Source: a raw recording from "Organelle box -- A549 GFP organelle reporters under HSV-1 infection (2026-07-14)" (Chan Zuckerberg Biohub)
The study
Live human A549 lung adenocarcinoma cells, each well carrying one GFP-tagged organelle marker, are left uninfected or given mCherry-tagged herpes simplex virus 1 (HSV-1) at MOI 3 and imaged every 3 h on a spinning-disk confocal.

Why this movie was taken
It is one of 32 virus-treated fields with this marker (wells C6, D6); 17 uninfected fields (A6, B6) are the controls. It was not chosen for what it shows. Four panels show one field: top left, GFP-ATP1B3 (plasma membrane marker), a maximum projection that may not span the cells' whole depth; top right, label-free phase, one plane; bottom left, the virus's mCherry, which fills infected cells, one plane; bottom right, Hoechst (DNA), one plane. There are only 6 frames, at 0, 3, 6, 9, 12 and 15 h after virus addition, so cells can move, divide or detach unseen between them. Scale 0.351 µm per pixel. Fluorescence is reduced in size and shown at fixed contrast with gamma 0.7; the brightest parts can saturate. Bleaching, drift and focus are not corrected. Fields of one well may overlap.

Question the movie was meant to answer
Do the ATP1B3 signal, cell shape, nuclei and viral mCherry signal change over 15 h after virus addition, and if so, when and in which cells?

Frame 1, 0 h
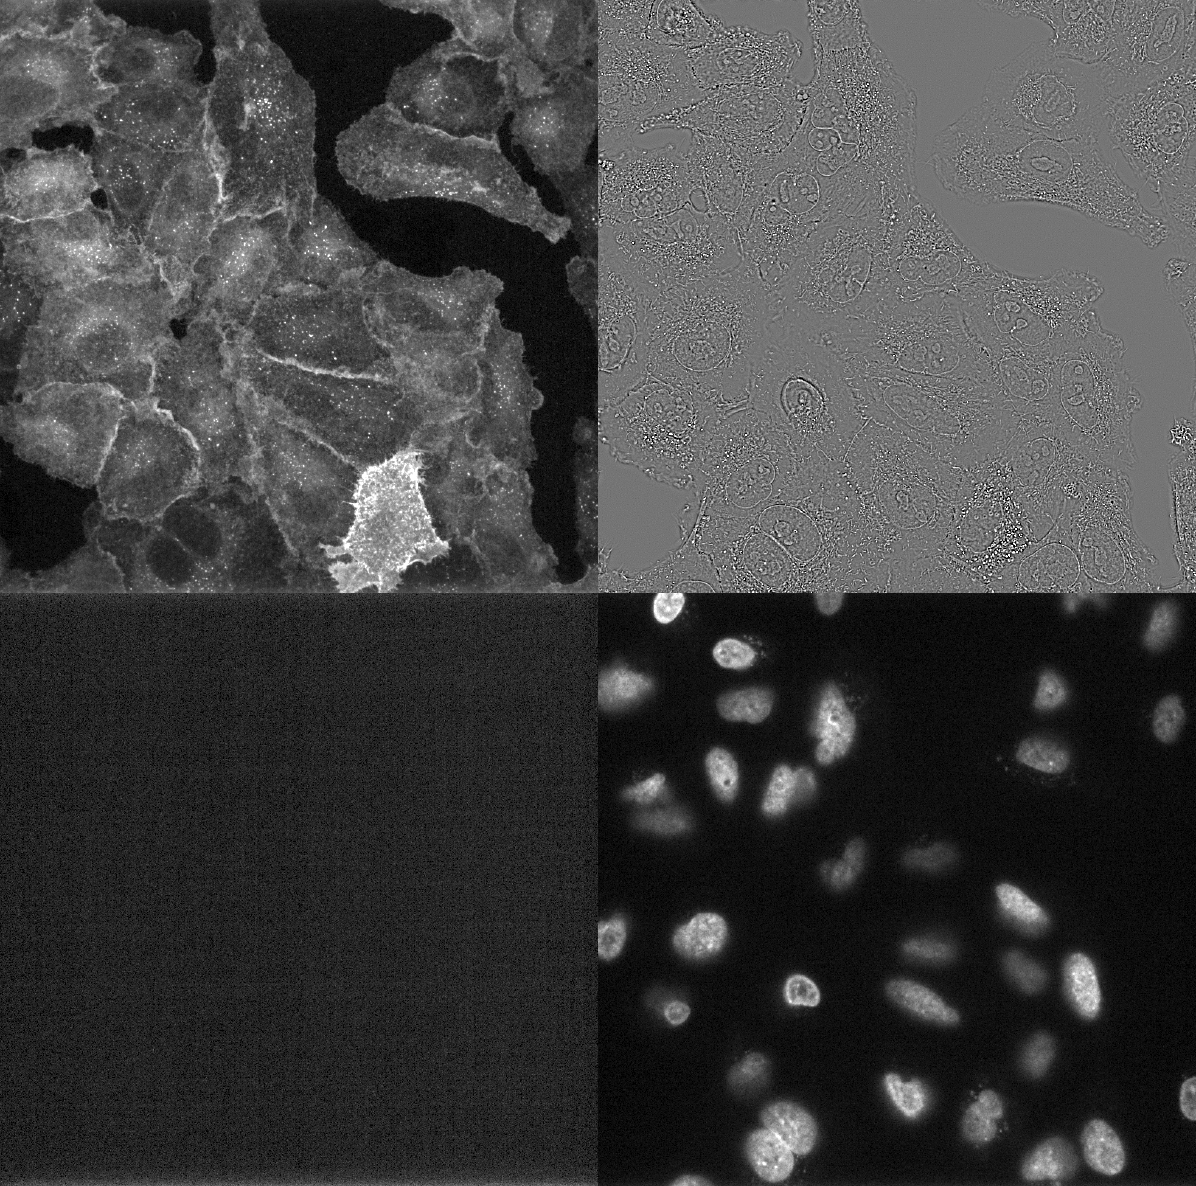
These A549 cells are a spreading, loosely joined epithelial sheet whose Na,K-ATPase pumps sodium out and potassium in. ATP1B3 is that pump's β3 subunit, which helps the catalytic α subunit fold and reach the surface, so the GFP follows both plasma membrane and membrane-protein traffic. HSV-1 is known to fuse with host cells, deliver its genome to the nucleus, replicate there and suppress host protein synthesis. At MOI 3, about 95% of cells should receive an infectious dose if the titre holds for A549. The experiment asks whether the pump marker, cell shape and nuclei change as viral mCherry appears.

For now the cells look uninfected: mCherry is at background, as expected before viral genes are expressed. The cells are flat and spread, with ATP1B3 over their surfaces, concentrated along many contacts where two membranes adjoin or overlap, and in puncta that are probably endosomes or lysosomes. Expression already varies, from one very bright cell with spiky edges to a dim cell with two abutting nuclei, so each cell must be its own reference. Most nuclei are smooth ovals with visible nucleoli in phase. A few are small with bright Hoechst rims, possibly stressed or dying cells, and this early the virus is an unlikely cause.

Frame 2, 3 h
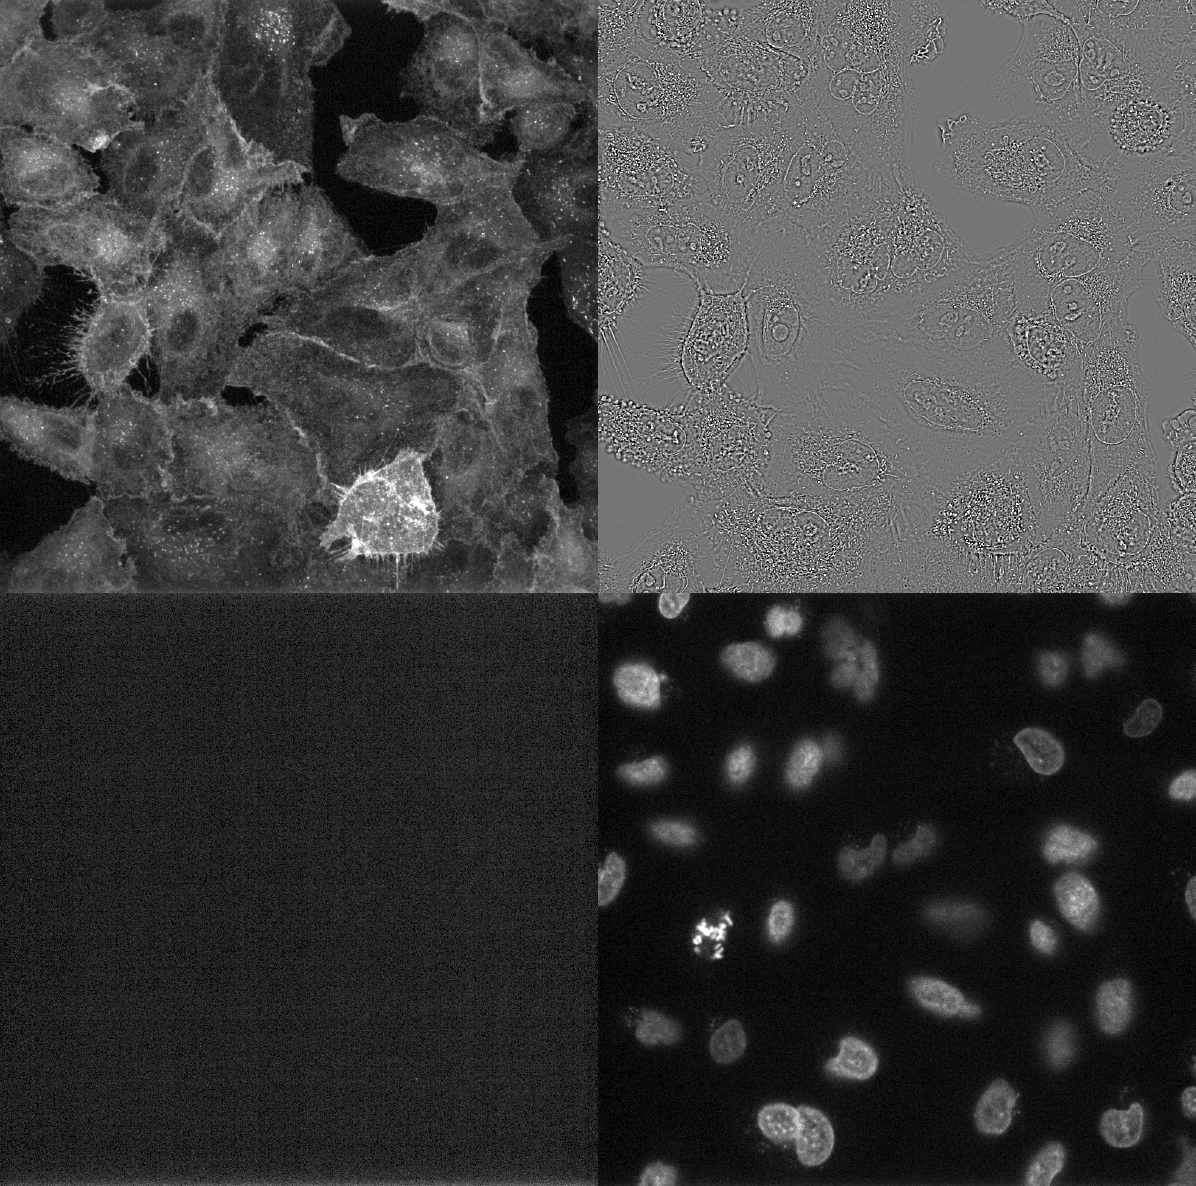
Most of these cells still behave like a healthy, motile sheet, and viral mCherry remains at background. Virus may already be inside, because a reporter must be transcribed, translated and matured before it shows, so the lack of signal does not mean lack of infection.

One cell at the left edge of the sheet has entered mitosis. Its chromatin is condensed into short, bright rods, probably prometaphase, and its body has drawn in, leaving radial ATP1B3-lined retraction fibres attached where it had been spread. Separate rods in an intact cell argue against apoptotic fragmentation. HSV-1 is known to block cell-cycle progression, so this cell was probably already committed to divide or not yet under viral control.

Neighbouring cells have migrated, narrowing the upper gap. The very bright ATP1B3 cell is more compact, with trailing fibres, which motility alone could explain. The small bright-rimmed nuclei are no longer evident where they were, so my suggestion of dying cells gains no support.

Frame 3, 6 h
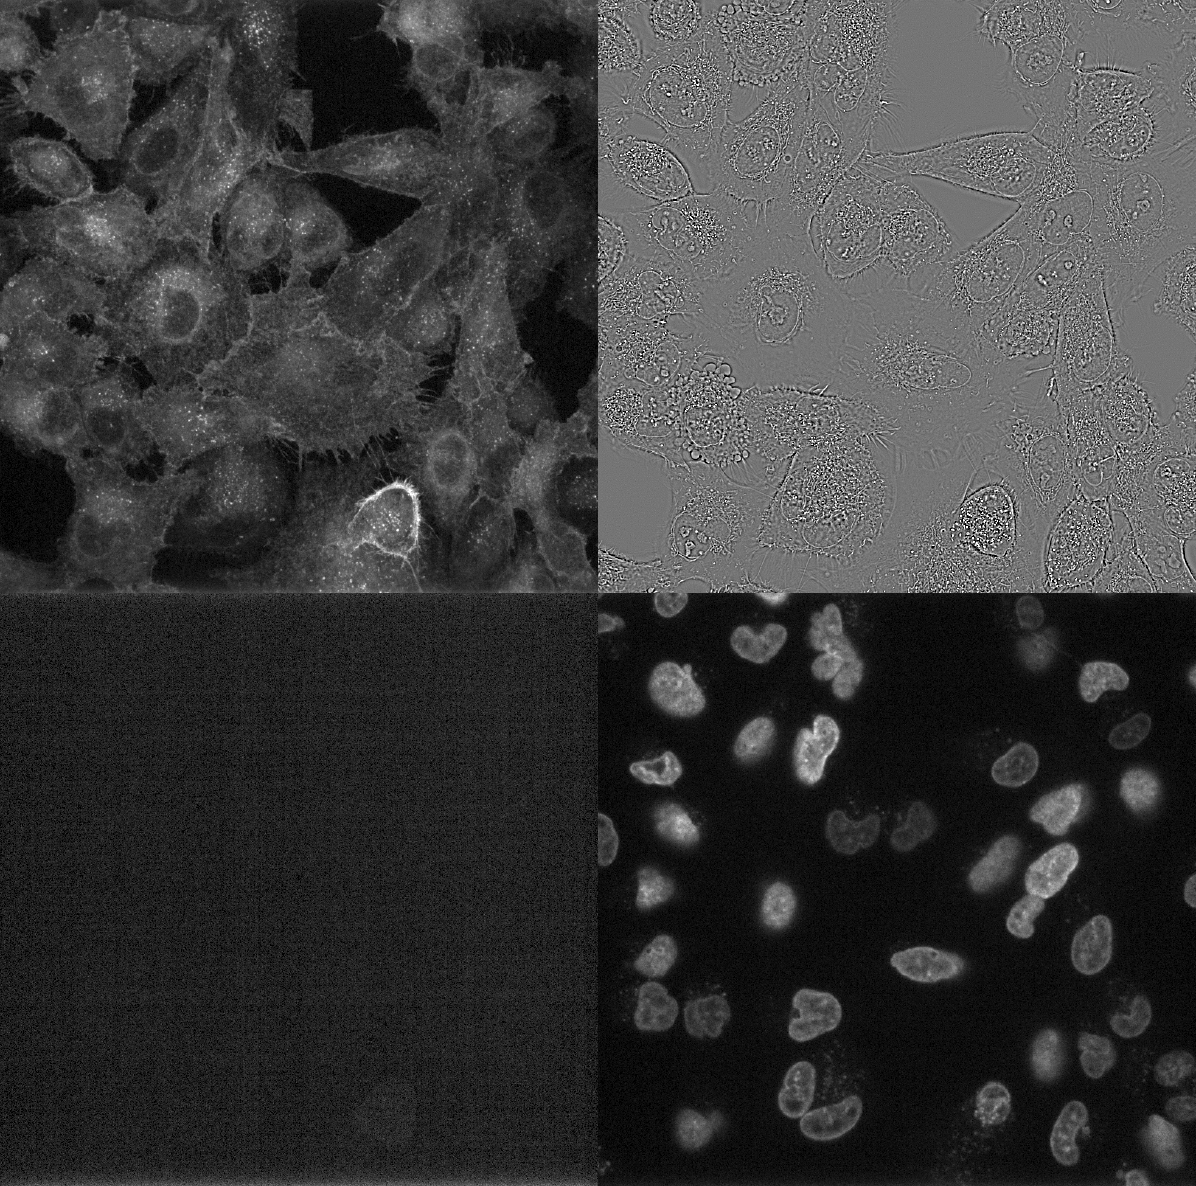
ATP1B3 is falling across the whole sheet before most cells show any viral reporter. Its total signal is about 60% of the 0 h level although cells still cover most of the field, whereas uninfected wells keep roughly 94–115% over the same 6 h. Bleaching alone therefore does not explain it. Cells are probably losing pump subunit through host shutoff plus altered trafficking or degradation; HSV-1 is known to reshape the cell-surface proteome by 6 h [PMC7539533], though that work does not establish ATP1B3 as a target.

Viral gene expression has probably begun in one cell: faint mCherry coincides with the very bright ATP1B3 cell. GFP bleed-through is unlikely, since this cell was brighter and wider at 3 h without mCherry. Its ATP1B3-bright area has since roughly halved and its summed signal has dropped by about 60%, leaving a rounded body rimmed by the marker. Contraction began before mCherry appeared, so cause and order remain open.

The mitotic cell probably divided: its condensed chromosomes are gone and two interphase nuclei now lie nearby, though a migrant could account for one.

A compact cell at the left has a hollow-looking nucleus, and about a quarter of nuclei have edges brighter than their interiors, against 0–8% in uninfected wells. Early viral replication compartments may be pushing chromatin outward before mCherry is detectable, although sharper nuclear focus contributes here.

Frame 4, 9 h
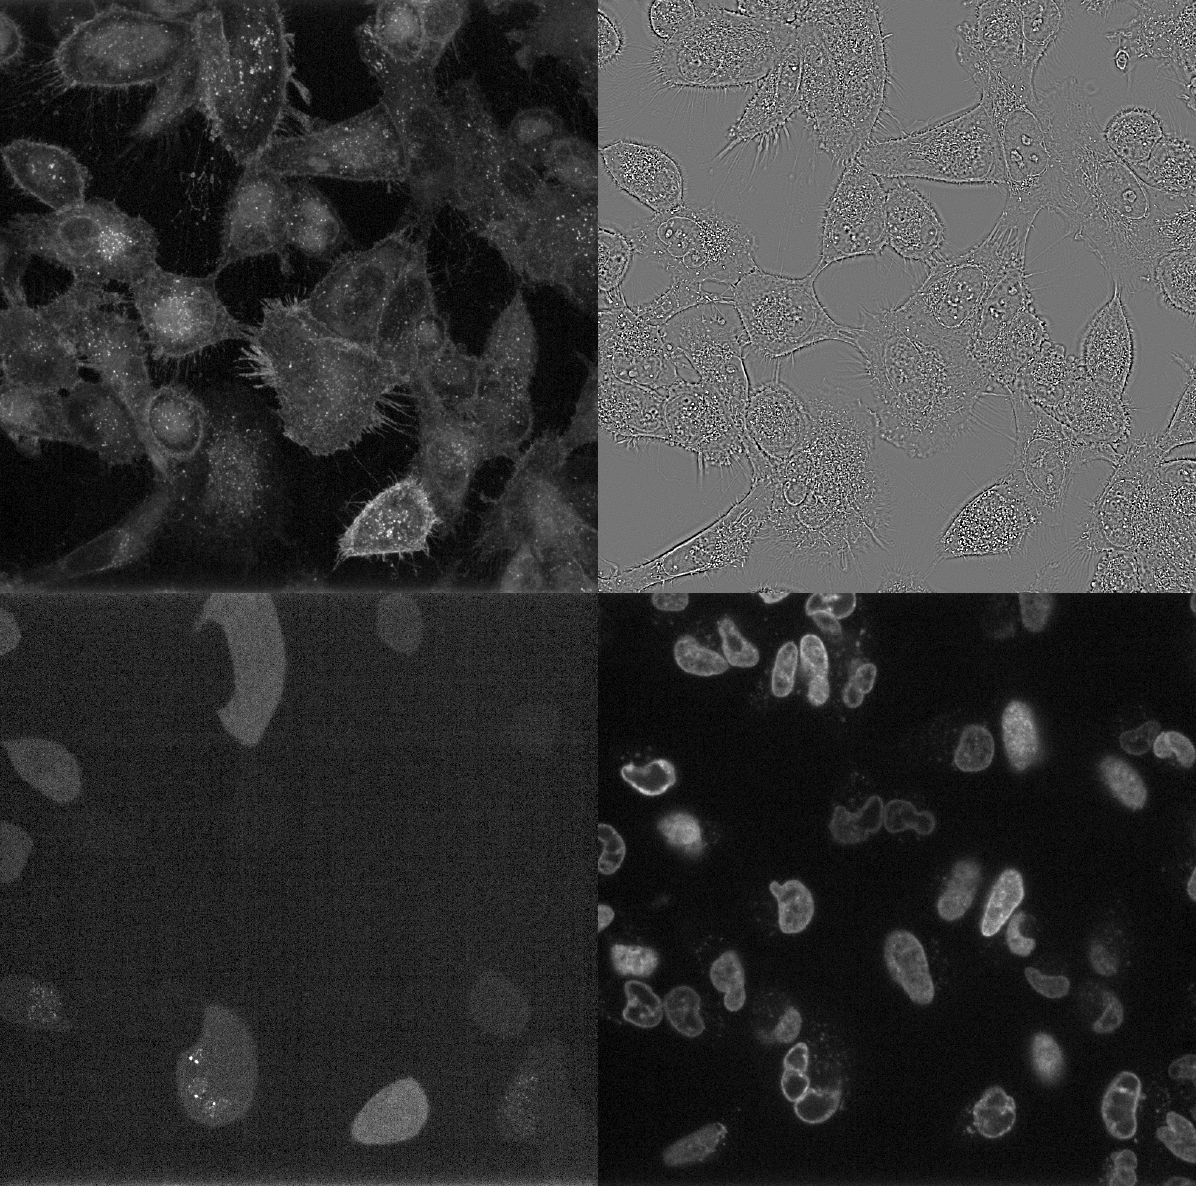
Viral gene expression has switched on across part of the sheet, probably because infected cells reach a detectable reporter level at different times; HSV-1 reporter onset is known to vary by more than 3 h between cells [PMC5671993]. mCherry now fills roughly ten cells to different degrees. It is brightest in the ATP1B3-bright cell, confirming the faint 6 h signal, while many cells remain at background.

Nuclear reorganisation is running ahead of the reporter in some cells. The compact left cell, now mCherry-positive, has a sharper DNA rim around a dark interior, and both nuclei of the dim two-nucleus cell are hollow. Yet several thin-rimmed nuclei sit in cells at or near mCherry background, including the dim central pair. About half of all measured nuclei are now brighter at the edge than inside, against 0–4% in uninfected wells. This favours replication compartments pushing chromatin outward over folding, though no viral-DNA marker proves it. In the two-nucleus cell, mCherry puncta lie mainly within the DNA rims, so they are probably nuclear accumulations of viral reporter protein rather than lysosomes.

The sheet is also losing spread area: cells have drawn in, leaving ATP1B3-lined retraction fibres and membrane-like streaks, while uninfected wells are closing their gaps. mCherry-negative cells retract too, so they may carry undetected infection or respond to neighbours. Total ATP1B3 is down to about 40% of its starting level and is similarly low in mCherry-positive and mCherry-negative cells.

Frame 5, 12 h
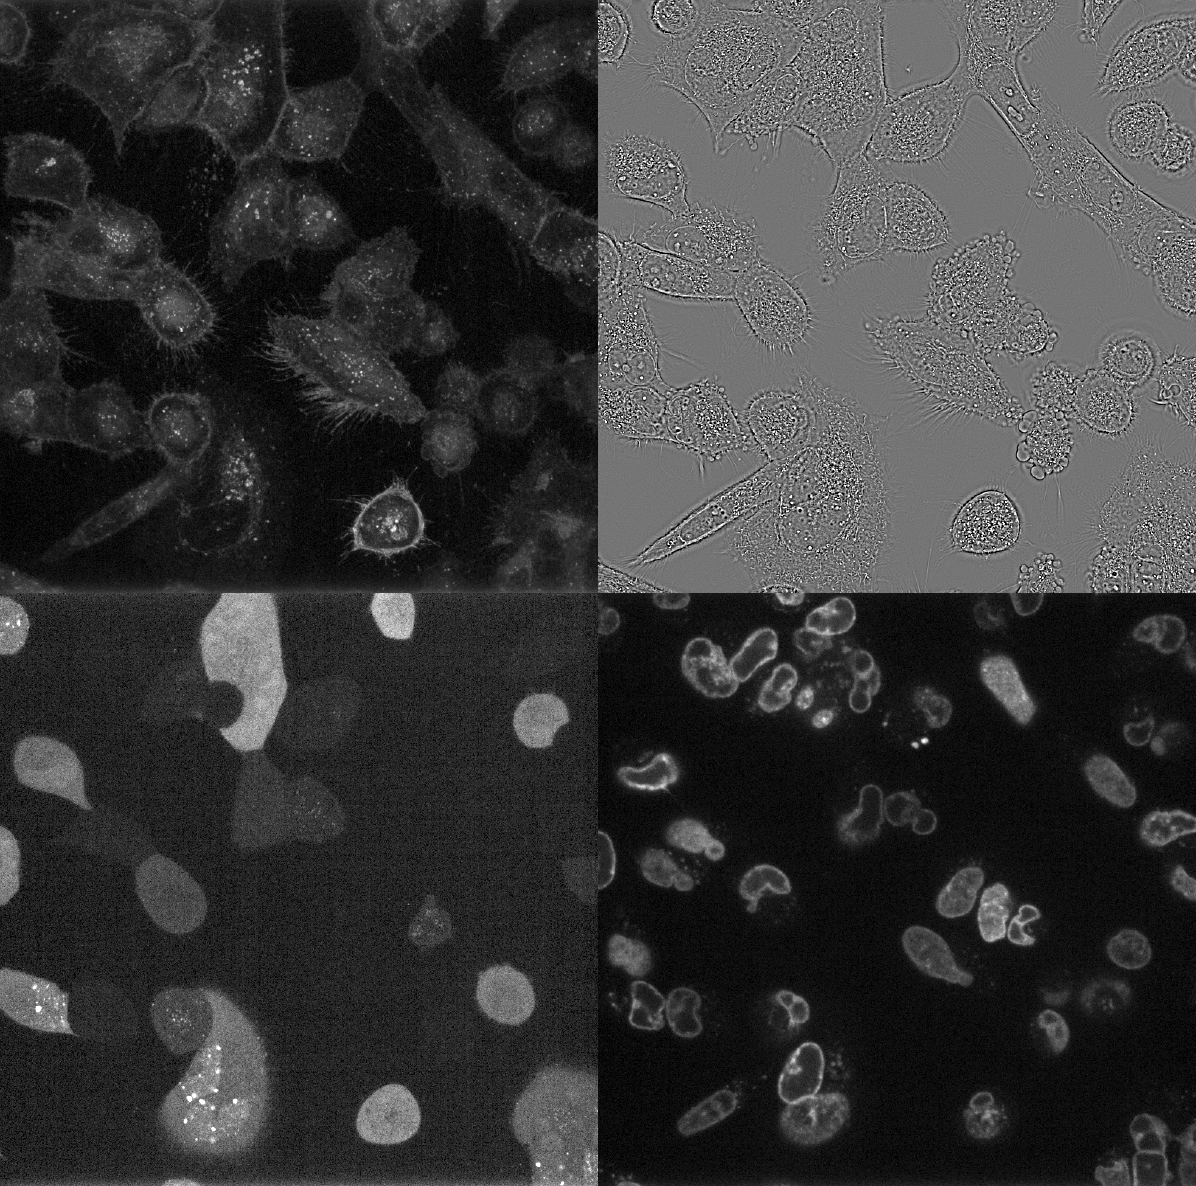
Viral gene expression is spreading and rising unevenly. Roughly twenty cells now contain mCherry, and the large upper cell has overtaken the ATP1B3-bright cell that led at 9 h. More nuclei have thin DNA rims or crescents, consistent with growing replication compartments. Two long cells along the right keep evenly filled nuclei and no detectable mCherry, but the cell at the end of their chain has a clearly hollow, rimmed nucleus while its mCherry is still close to background. Chromatin displacement can therefore become visible before the reporter.

The sheet is breaking up, but retraction does not track mCherry. The central and lower-right cells have drawn in and blebbed, many with little or no mCherry, while the strongly positive two-nucleus cell stays flat. Uninfected wells have formed an almost continuous sheet by this time, so the retraction belongs with virus exposure even where mCherry is absent. Blebbing means cortical actomyosin is pushing out detached membrane. These cells may be in abortive or slow infections, or responding to neighbours' signals; HSV-1 is known to restrain apoptosis once its genes are expressed. Condensed DNA bodies beside the upper cell support some death.

ATP1B3 remains at cell edges, but its total has fallen to about a quarter of the 0 h level. What is left stands out more as large internal puncta in several cells, suggesting that pump subunits are collecting in endosomes or lysosomes; uninfected cells show no such build-up.

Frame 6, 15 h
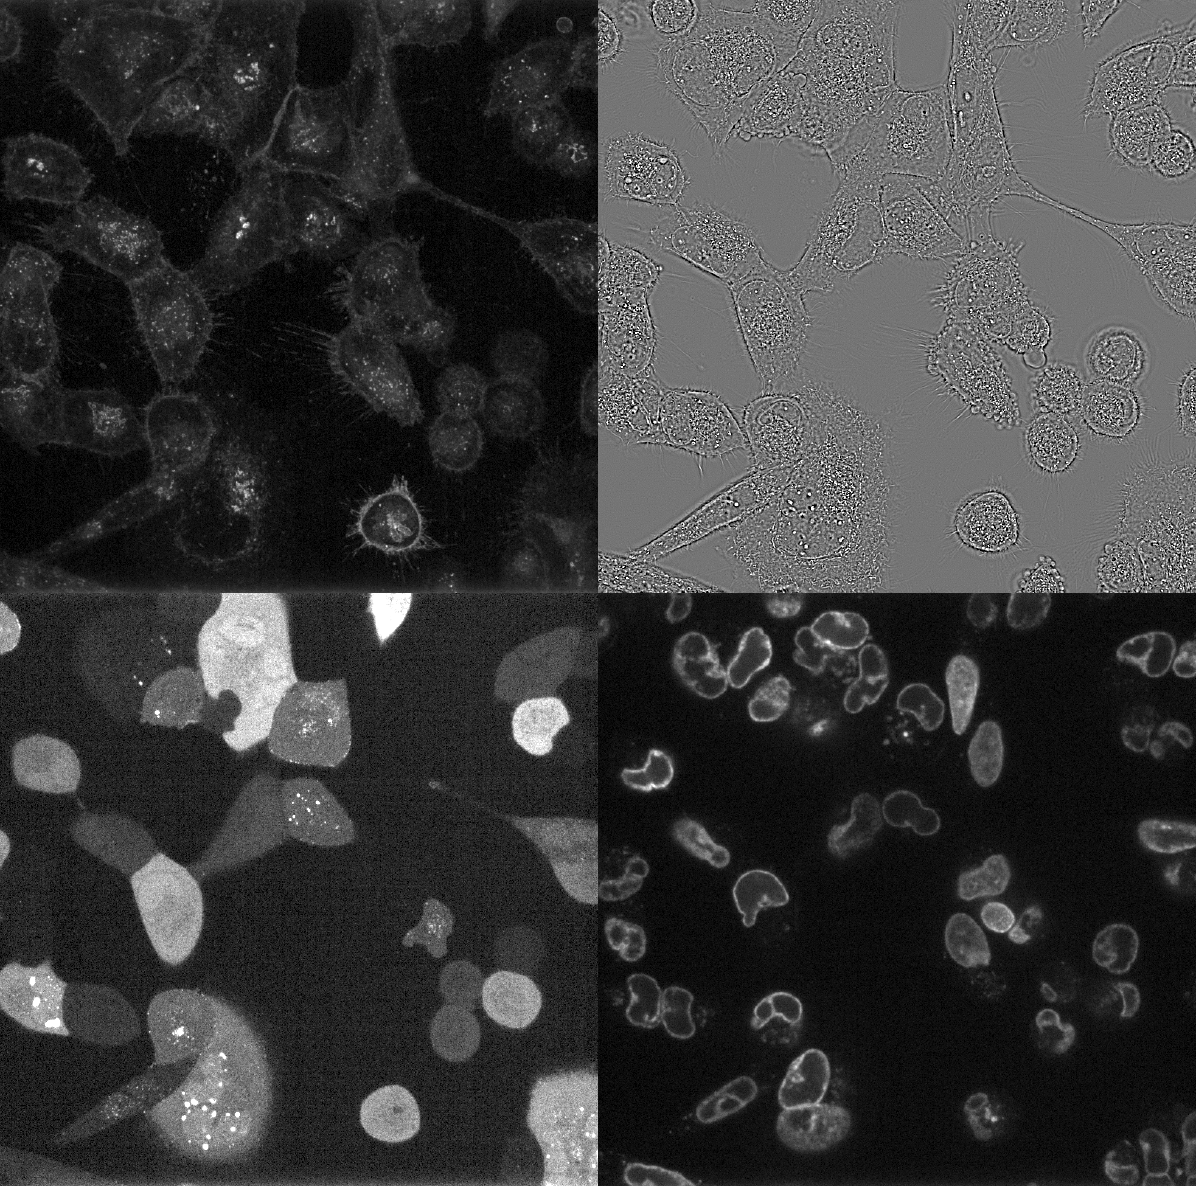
Viral expression is still recruiting cells, and lateness does not mean escape. The square cell beside the large upper one, barely positive at 12 h, now has clear mCherry with puncta, and its nucleus is a thin DNA rim. The lower-left spindle has followed. At the right, a cell tethered by a thin process to two mCherry-negative neighbours is now clearly positive. Its nucleus was already rimmed at 12 h, when its mCherry was close to background, and still has a bright edge, so chromatin displacement preceded visible expression there. The two neighbours keep filled nuclei and no mCherry.

Two lower-right cells that were blebbing at 12 h have become smooth and round, and now contain mCherry. That weakens my suggestion of abortive death there; probably slower infections passed through a blebbing phase. In the mostly negative central group, one nucleus now has a much smaller, rounder profile, but its Hoechst is no more intense than before. Without that condensation, reorientation or a change of optical plane is as plausible as death.

ATP1B3 persists at edges and retraction fibres, but its total is down to about one sixth of the 0 h level, while uninfected wells hold roughly 90–130%. The remainder gathers into tight clusters beside several nuclei, probably through altered trafficking; comparable clustering is absent from the uninfected sheets, which also do not retract. Both changes therefore accompany virus exposure, although their molecular cause is not shown.

